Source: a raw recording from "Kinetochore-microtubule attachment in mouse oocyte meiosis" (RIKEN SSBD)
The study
The authors ask how the stability of attachments between kinetochores and microtubules is regulated in space and time during meiosis I in mouse oocytes, looking at kinases and phosphatases.

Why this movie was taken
It is one of a set of recordings of oocytes expressing different PP2A regulatory subunits (B55, PR72, B56), each fused to three mEGFPs, apparently to compare where they localise. Several oocytes were filmed per subunit; nobody chose this one for what it shows. Here the subunit is B55, by the folder name. No drug treatment is stated. Left: fluorescence, green the B55 fusion, magenta H2B-mCherry (chromosomes), a maximum projection of 17 confocal planes 1.5 µm apart, so depth is lost. Right: transmitted light, middle plane only. 57 frames about 15 min apart, 0 to 839.2 min; 0.068 µm per pixel, field 30 µm. The stage at the first frame is not recorded. Whole-field jumps are probably re-centring. Images are smoothed, gamma 0.8, with fixed contrast per channel for this movie, so a weak channel may be mostly background; bleaching is uncorrected. One frame is missing and black.

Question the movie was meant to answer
Where is the B55 fusion relative to the chromosomes over time, and does this change?

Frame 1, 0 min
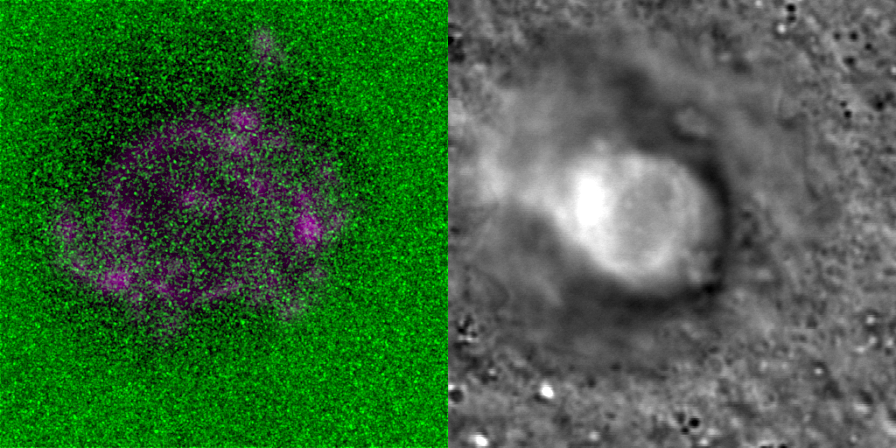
This is a fully grown mouse oocyte still in meiotic prophase I, with its large nucleus, the germinal vesicle, apparently intact. Transmitted light shows a smooth, organelle-poor nuclear area within granular cytoplasm, and in it a round body about 10 µm across, most likely the nucleolus. H2B-mCherry marks decondensed chromatin: a faint shell rings the nucleolus, the arrangement typical of fully grown oocytes, with a few brighter clumps that are perhaps heterochromatin. No separate bivalents can be seen.

In other work, rising CDK1–cyclin B activity breaks down the nuclear envelope, the chromosomes condense, and a spindle assembles without centrosomes. Kinetochores then attach to microtubules, and these attachments are stabilised slowly over several hours before homologues separate and a polar body is extruded. Aurora B/C destabilises attachments, while PP2A-B56 opposes it (PMC7072534); the regulatory subunit decides where PP2A acts. B56 is known to bind kinetochores, whereas B55 is better known for reversing CDK1 phosphorylation. The recording asks whether B55 ever joins the chromosomes.

For now it does not: the B55 fusion fills the cytoplasm and is depleted across the nucleus, so the envelope probably keeps it away from chromatin. Immunostaining of the native protein gave a different picture, with B55α mainly nuclear at this stage (PMC5432312), so the fusion or its B55 isoform may not report the whole native pool. The sparse signal over the nucleus could be noise or cytoplasm above and below it, because the planes are projected together.

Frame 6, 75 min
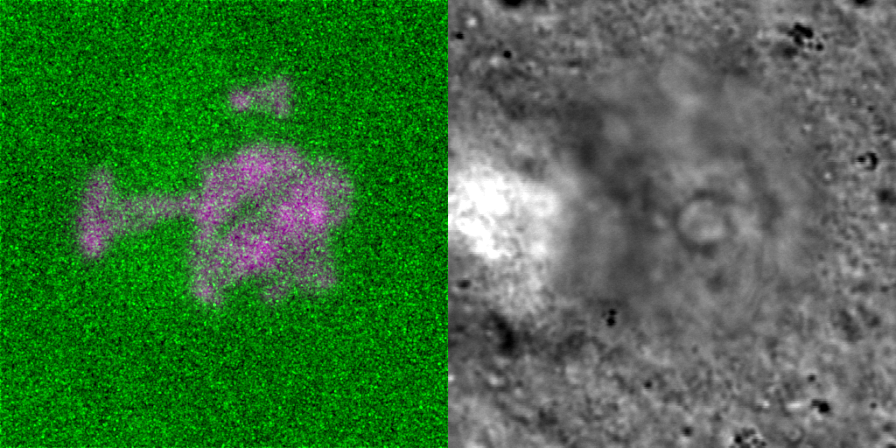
The oocyte has resumed meiosis: between 45 and 75 min its nuclear envelope breaks down. At 45 min the nuclear rim was still sharp, the nucleolus was about 10 µm across and ringed by chromatin, and B55 was still depleted inside. By 75 min the rim is gone, only a round remnant about 3 µm wide remains, probably of the nucleolus, and B55 fills the former nuclear space. This supports the envelope as the barrier that kept B55 out.

The chromatin has gathered into a brighter, denser mass, with one group set apart and another trailing at the side. Condensation concentrates H2B-mCherry, but bivalents cannot yet be told apart. Rising CDK1 activity probably drives both the condensation and the disassembly of lamina and nucleolus.

B55 can now reach the chromosomes but shows no clear enrichment on them. It looks slightly brighter around them, perhaps because organelles still leave more fluid volume in the former nuclear area.

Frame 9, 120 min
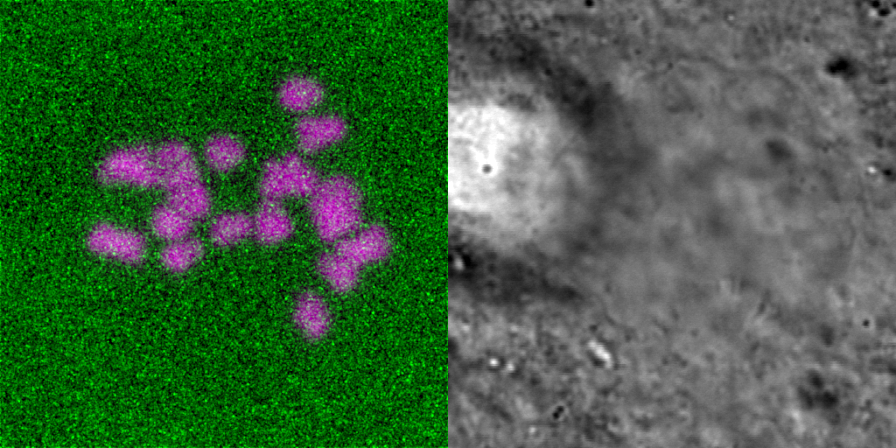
The oocyte has finished condensing its chromosomes and is now spreading them apart, so it is in early prometaphase I. The chromatin first drew together into a lumpy, compact mass by 90 min. It then separated into short, dense bodies by 105 min and spread to about 20 µm across by 120 min. Around 15 to 20 bodies can be counted, some overlapping, which fits the 20 bivalents of a mouse oocyte.

In other work, microtubules growing around and among the chromosomes push them outward onto the surface of the forming spindle. That probably drives this spreading, though microtubules are not labelled here. The nucleolar remnant shrank to about 2 µm at 90 min and is gone by 105 min. Thin wavy lines around the smooth former nuclear area may be folded envelope membrane.

B55 stays diffuse, with no foci or clear enrichment on the bivalents. Its slight brightness around the chromosomes at 75 min has not persisted. The overall signal is dimmer, possibly from bleaching.

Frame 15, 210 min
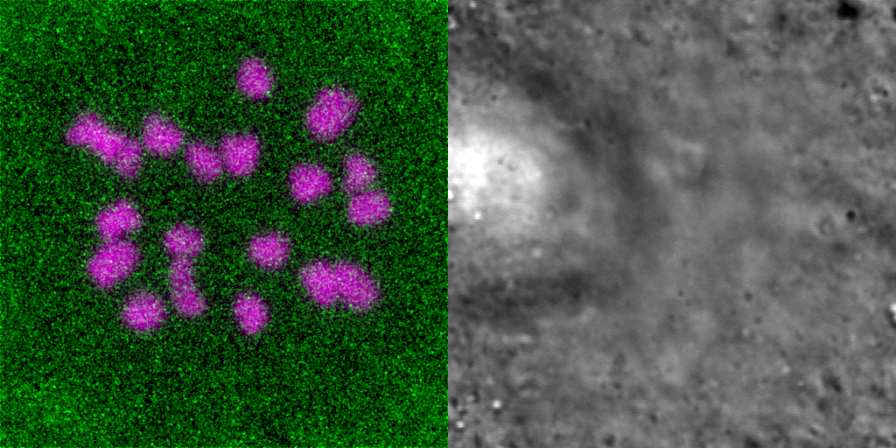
The oocyte remains in prometaphase I: its bivalents have moved apart within a territory that hardly grew, from about 20 to 22 µm across. Clumped groups at 120 min have opened into roughly 18–20 mostly separate bodies, several still touching, with no sign of two separating sets. Most shifts between frames are small, so this is gradual rearrangement, as expected while early attachments are made and corrected.

Many bodies now look rounder. In other work, chromosomes form a belt around the young spindle and then align. The wide, plate-less pattern could mean that alignment is incomplete, or that a belt or plate is seen along the spindle axis; the projection cannot separate these.

B55 still forms no kinetochore-like foci. Its signal has dropped among the bivalents relative to the surrounding cytoplasm, increasingly clearly from about 165 min. Bleaching alone would not readily explain this local difference, so the growing spindle probably partly excludes the fusion.

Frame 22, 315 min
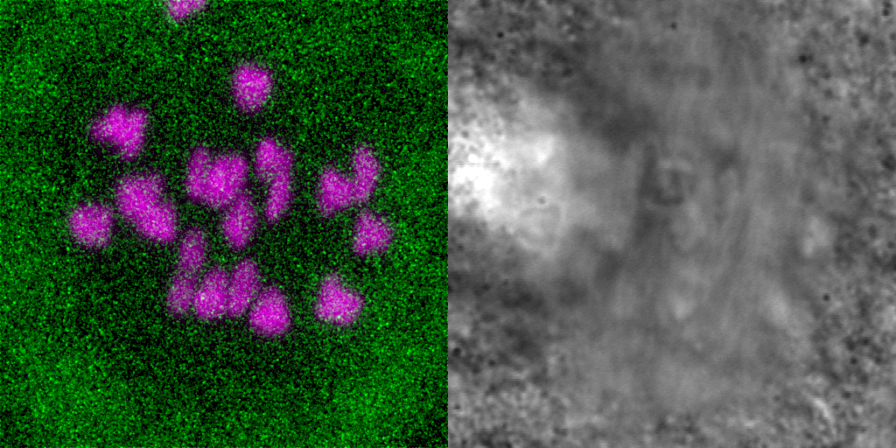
The oocyte is still in prometaphase I, but its bivalents now appear to be coming under pull along a shared spindle axis. They shuffle more between frames after 225 min, and from 270 min several change from round to rod-like and lie roughly parallel. At 315 min, faint fibres run in about the same direction through the organelle-poor region, probably spindle microtubule bundles. This suggests that some homologous kinetochores are being pulled toward opposite poles, though without kinetochore or microtubule labels, rotation into side view could also contribute.

Congression remains incomplete: the bivalents are scattered along this axis, and one lies apart at the field edge, perhaps near a pole. This makes the end-on plate considered at 210 min less likely, unless the spindle has since turned.

B55 becomes more clearly depleted across the spindle region, beyond the chromosomes themselves, while staying brighter in outer cytoplasm. That supports exclusion by the spindle; no kinetochore-like foci appear.

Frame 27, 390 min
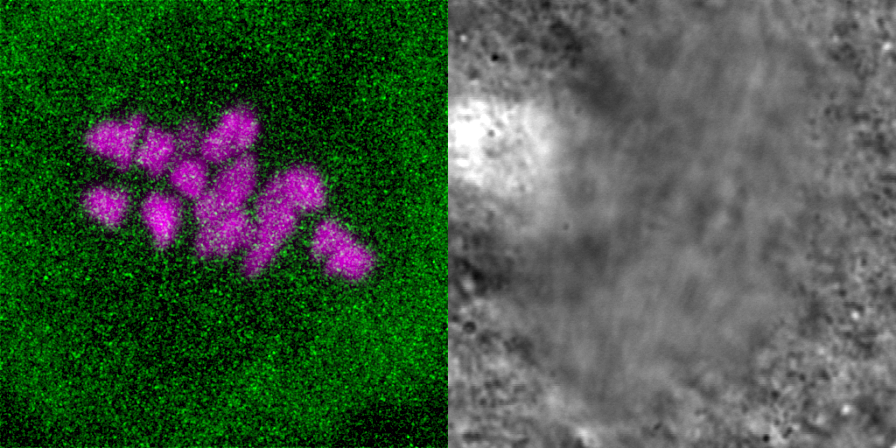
The oocyte is congressing its bivalents to the middle of the spindle, moving from prometaphase toward metaphase I. Those near the poles join last: one on one side is drawn in between 345 and 360 min, then two on the other side by 375 min, the outermost apparently by several micrometres within one frame. Chromosomes spread over more than 20 µm along the spindle axis at 315 min now form a loose, tilted band still about 20 µm across but only about 10 µm deep. Fine fibres run roughly across this band, supporting the axis inferred earlier.

Lateral transport by kinesins and balanced pulling on paired homologous kinetochores probably drive this; neither is labelled. Uneven spacing suggests that alignment is still being refined, and no homologues visibly separate.

B55 remains depleted on both sides of the band, as expected if the spindle excludes it. It gains no kinetochore-like foci as the bivalents align, so B55 shows no detectable recruitment at this step.

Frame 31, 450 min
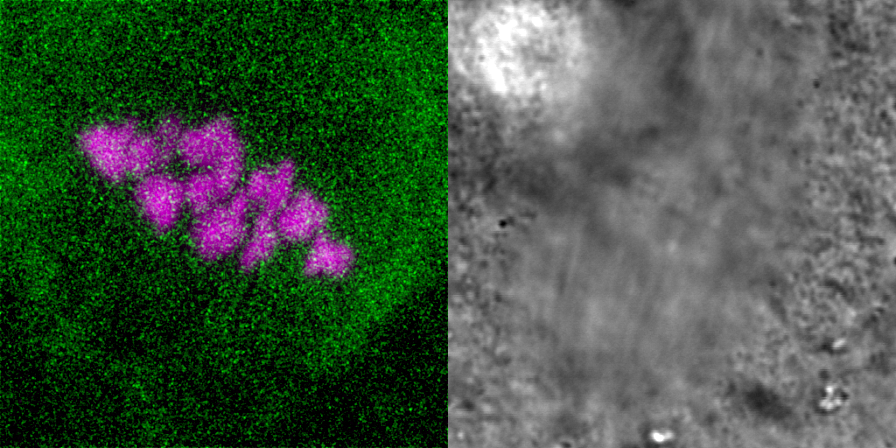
The oocyte is still refining chromosome alignment, in late prometaphase or early metaphase I. Its bivalents stay in a band about 20 µm long, which reopens and tilts by 405 min. Rod-shaped bivalents project toward one pole at 420 and 435 min, then are drawn in by 450 min, leaving the band more closely packed, about 9 µm deep compared with 11. Such excursions fit continued correction and rebalancing of attachments; no homologues visibly separate.

The spindle may also be starting to migrate along its long axis. The bright round cytoplasmic body beside it shifts by roughly 6–7 µm relative to the chromosomes, mainly at 405–420 and 435–450 min. In other work, actin drives spindle migration toward the cortex, but here the body itself could be drifting.

B55 remains low over the spindle and brighter along its flank, without kinetochore-like foci; specks over chromosomes resemble background noise. A second B55-poor zone widens beyond one pole, possibly as the oocyte's edge comes nearer, though no cortex is visible.

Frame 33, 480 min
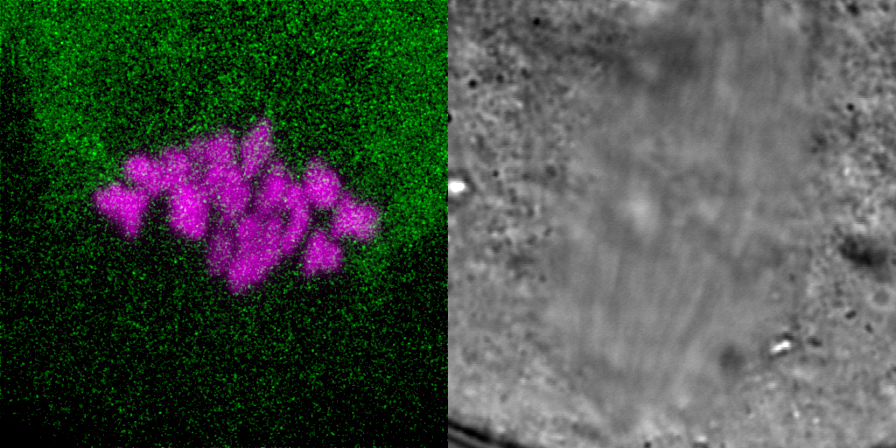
The oocyte appears to be moving its spindle toward the cortex, with one pole leading. The round cytoplasmic body recedes behind the chromosomes and has almost left view by 480 min, while a curved boundary, probably the oocyte's edge, appears beyond the opposite pole. Drift of that body alone would not explain both changes, so migration along the spindle axis is now better supported. Clearer fibres run from the chromosomes toward the leading pole, and actin probably powers the movement.

Migration proceeds before alignment is tight. A rod-shaped bivalent projects toward the leading pole at 465 min, and one still does at 480 min, so the closer packing at 450 min was temporary. The band is about 19 µm long and 11 µm deep, and no homologues visibly separate.

B55 stays off the bivalents and remains brightest in cytoplasm beside the trailing half. Its low-signal zone now covers the cortical side beyond the spindle too, perhaps because less cytoplasm is projected near the curved edge.

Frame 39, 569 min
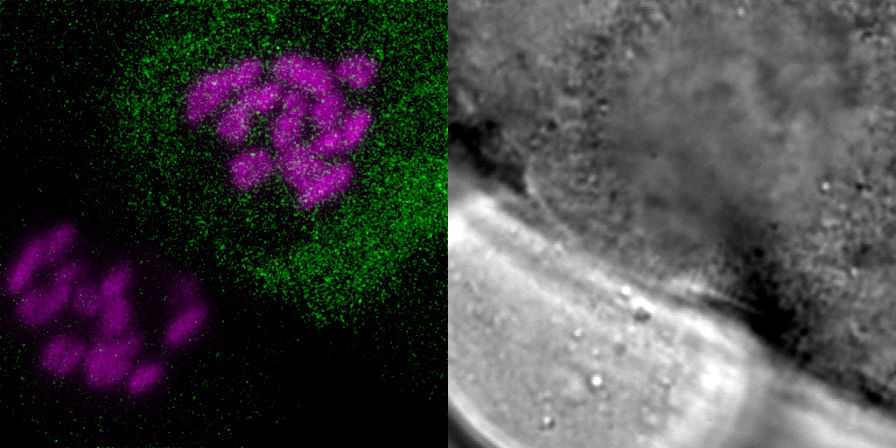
The oocyte has gone through anaphase I, separating its homologues and driving one set into a forming first polar body. It still held a single chromosome band at 554 min, but by 569 min two sets lie about 18 µm apart, so separation was faster than the sampling. In other work, APC/C activation frees separase, which cleaves cohesin along chromosome arms. Each body is now probably a dyad, fitting the dimmer H2B-mCherry.

Alignment was never perfect beforehand: rods projected toward the poles at 510–539 min. The band and cortex then turned together, suggesting the oocyte rolled while keeping its spindle axis toward the cortex. The outer set now lies in a smooth, organelle-poor compartment, confirming cortical migration; the single transmitted plane cannot show whether cytokinesis is complete.

B55 remains in oocyte cytoplasm, without enrichment on the retained set. It is low between the sets and nearly undetectable in the polar body. Another, brighter B55 oocyte of this set shows clear fusion in a compartment that appears to be its polar body, so the apparent absence here is better read as weak signal lost to depth and contrast than as failure to inherit B55. The dimmer chromosomes in the polar body also point to optical loss.

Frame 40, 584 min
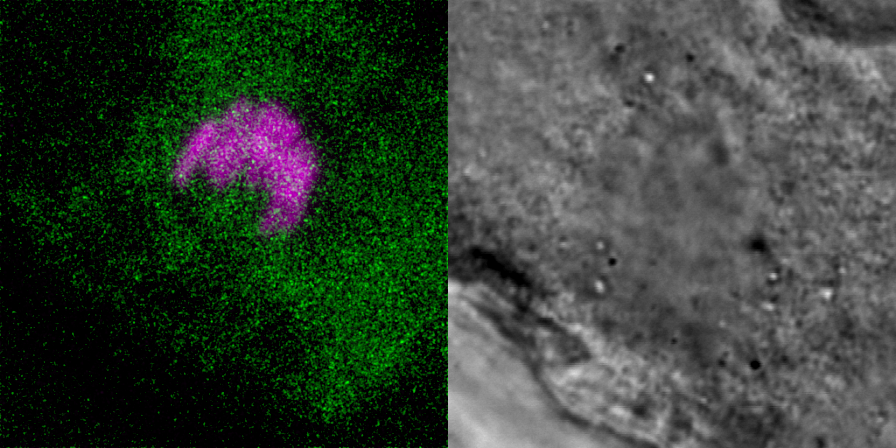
The oocyte is probably passing from anaphase into telophase I, gathering the homologues it kept into one compact mass. The dyads that could be told apart at 569 min have merged into a crescent about 9–10 µm across, compared with about 13 µm before. Its hollow faces roughly toward the nearby oocyte edge. In other work, chromosomes cluster at this stage as CDK1 activity falls partway, then enter meiosis II without rebuilding a nucleus. A changed viewing angle could contribute to the crescent shape.

The polar-body set has left view, and granular cytoplasm now lies between the retained set and the edge. Rolling of the oocyte or re-centring probably explains this, so completion of cytokinesis cannot be judged.

B55 surrounds the mass and enters its hollow, but its signal over the chromosomes only resembles nearby cytoplasm. Any role in reversing CDK1 phosphorylation at this exit would therefore not require visible chromosome recruitment.

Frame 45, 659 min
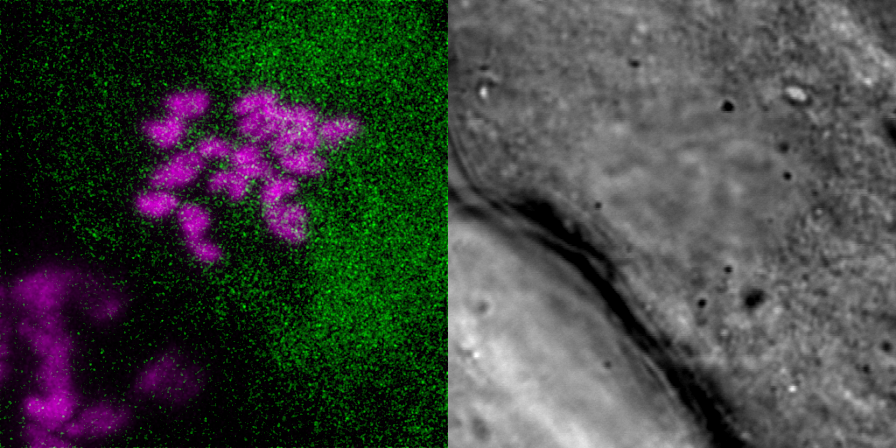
The oocyte has gone from meiosis I toward meiosis II without visibly rebuilding a nucleus: its retained chromosomes stayed condensed and are now spreading again, probably in prometaphase II. The crescent became a compact bar by 599 min and an oval about 10 by 6 µm at 614 min. It opened into a disc about 10 µm across by 629 min, perhaps partly through rotation. By 644 min it had broken up into separate bodies, presumably dyads, spread over about 15 µm at 659 min. In other work, CDK1 activity rises again here and a second spindle forms; the smooth, faintly fibrous area beneath the chromosomes fits this.

A large round inclusion came into view on the inner side of the chromosomes from 599 min, with a sharp outline at 629 and 644 min, and had left by 659 min. It contains no organelles, and the B55 signal is low over it at 599 and 614 min. It is too smooth and too far from the chromosomes to be a nucleus; it may be an oil droplet left by microinjection, and perhaps the bright body seen beside the first spindle.

The polar-body chromosomes return to view, clumped and blurred, inside the smooth compartment. A sharp, dark boundary now divides it from the oocyte, so cytokinesis is probably complete.

B55 still shows no chromosome enrichment or kinetochore-like foci. It is brightest in the deeper cytoplasm and nearly undetectable in the polar body, although poorer imaging there may contribute.

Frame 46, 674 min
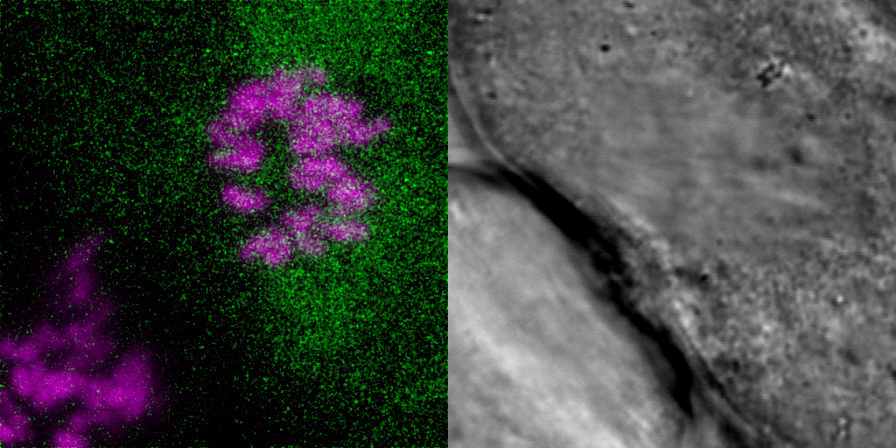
The oocyte is still organising its chromosomes in what is probably prometaphase II. The loosely scattered dyads at 659 min have rearranged into an incomplete ring about 12–13 µm across, around a chromosome-free centre. Straighter fibres now run through the smooth, organelle-poor region that overlaps them, so a second spindle is probably becoming more ordered. Chromosomes pushed to the surface of a young spindle could form such a ring. However, several dyads lie roughly parallel to the fibres, so this could also be two unaligned groups along the spindle axis; the projection cannot decide. No metaphase plate has formed.

The set has also moved roughly 2.5–3 µm deeper from the polar-body boundary, perhaps through spindle growth or rotation. The polar-body chromosomes remain clumped and blurred.

B55 is no brighter in the ring's centre than nearby and forms no kinetochore-like foci. Specks over the dyads increase mainly where they now overlap brighter deep cytoplasm, so they do not show recruitment.

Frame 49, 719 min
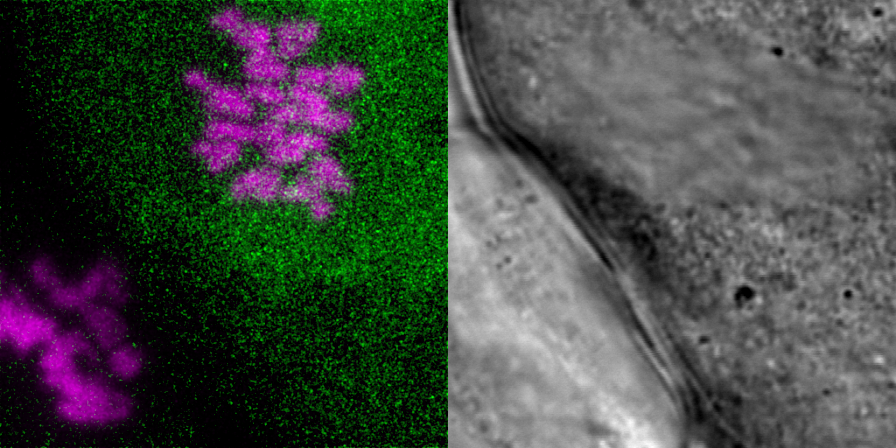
The oocyte is probably still in prometaphase II, now gathering its dyads toward the middle of the second spindle. The chromosome-free centre seen at 674 min is gone by 689 min, so the ring was a passing arrangement, closed by inward movement or turned into side view. One small group, left about 4 µm away toward the oocyte edge at 689 min, is progressively rejoined by 719 min. Such a laggard, with many dyads elongated along the spindle fibres, fits sister kinetochores being captured and pulled toward opposite poles. The set lies across the fibres but is still about 14 µm long and 12 µm deep, so no tight plate has formed.

The broad dark gap beside the polar body narrows to fine parallel lines, probably two closely apposed plasma membranes, which supports separation of the two cells. A change of focal plane could contribute.

B55 remains brighter in cytoplasm flanking the spindle, with no kinetochore-like foci. Its signal now reaches farther toward the edge, but is no higher on the dyads than around them.

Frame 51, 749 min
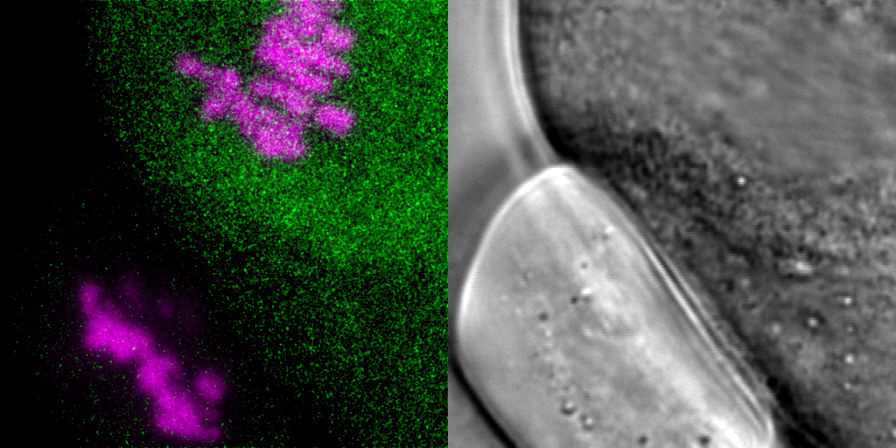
The oocyte may be tightening its dyads into a band, in late prometaphase II, but alignment is not finished. The whole set is about 11 µm deep at 734 min. By 749 min the core of its visible part is only about 6–7 µm deep, although a small group juts several micrometres toward the oocyte edge and one dyad lies on the opposite side. Part of the set now lies beyond the field, so the narrowing cannot be checked for all dyads. The outliers lie roughly along the spindle fibres, fitting continued attachment correction, and no sisters visibly separate.

The polar body shifts several micrometres along the oocyte surface relative to the spindle, or appears to as the oocyte rolls. Its rounded end is now outlined, supporting its separation from the oocyte. Its chromosomes go from scattered clumps to a narrow, uneven bar about 14 µm long; this could be real gathering or a side view.

B55 surrounds the dyads without foci or enrichment. It remains nearly undetectable in the polar body, but is also dim in adjacent oocyte cytoplasm, so optical loss still probably contributes.

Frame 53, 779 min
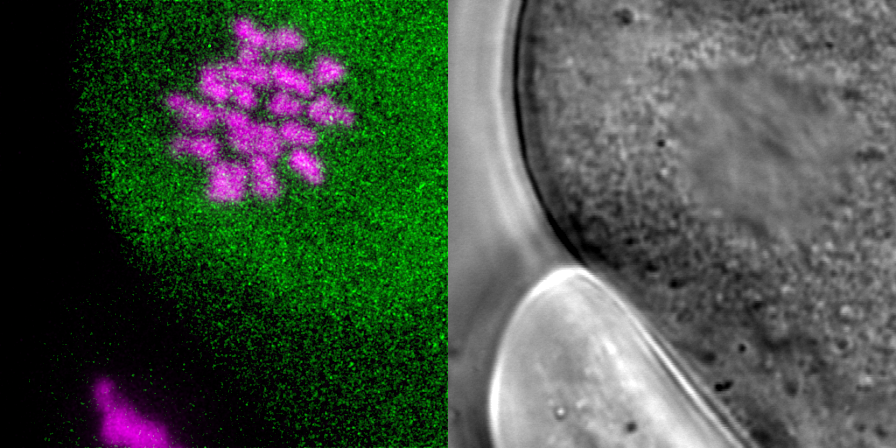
The oocyte has not kept the narrow chromosome band of 749 min, so that tightening was either temporary or partly a side view. The dyads had already opened out by 764 min, when part of the set was still beyond the field. By 779 min the whole set is in view: about 18–20 bodies, some touching, fill a patch roughly 13 µm across. Many remain elongated along the faint spindle fibres, as expected if their sister kinetochores are pulled toward opposite poles. Their spread along that direction could mean incomplete alignment, but a plate tilted toward the viewer would look similar. The polar body recedes about 4–6 µm relative to the dyads, mostly by 764 min, so the oocyte was probably turning while the band opened; the oocyte edge then sharpens. No two sets separate, so nothing indicates anaphase II.

B55 reaches close to the sharpened oocyte edge, and no foci appear as the dyads become easier to resolve individually. Signal over them resembles that of nearby cytoplasm, strengthening the case against detectable chromosome recruitment in meiosis II. B55 stays nearly undetectable in the polar body.

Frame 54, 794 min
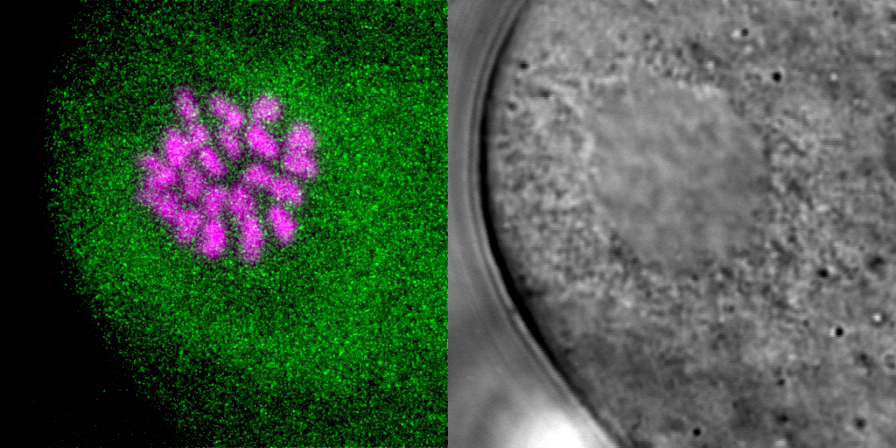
The oocyte has probably turned its second spindle nearly end-on to us, so we now look down onto a metaphase II-like plate. The roughly 20 dyads form an even, round patch about 12 µm across, many pointing outward at its rim. It now coincides with a round, organelle-poor area of similar size, whereas at 779 min the two were offset by several micrometres. The long fibres there have given way to a fine mottle, as expected if microtubule bundles are seen in cross-section. This favours the tilted plate over the incomplete alignment considered at 779 min, although the projection hides how thin the plate is. The polar body has dropped farther back and out of focus, supporting rolling of the oocyte. No sisters visibly separate, consistent with the metaphase II arrest known in unfertilised eggs.

B55 surrounds the spindle and is weaker in the gaps between dyads, again suggesting partial exclusion by the spindle; no kinetochore-like foci appear.

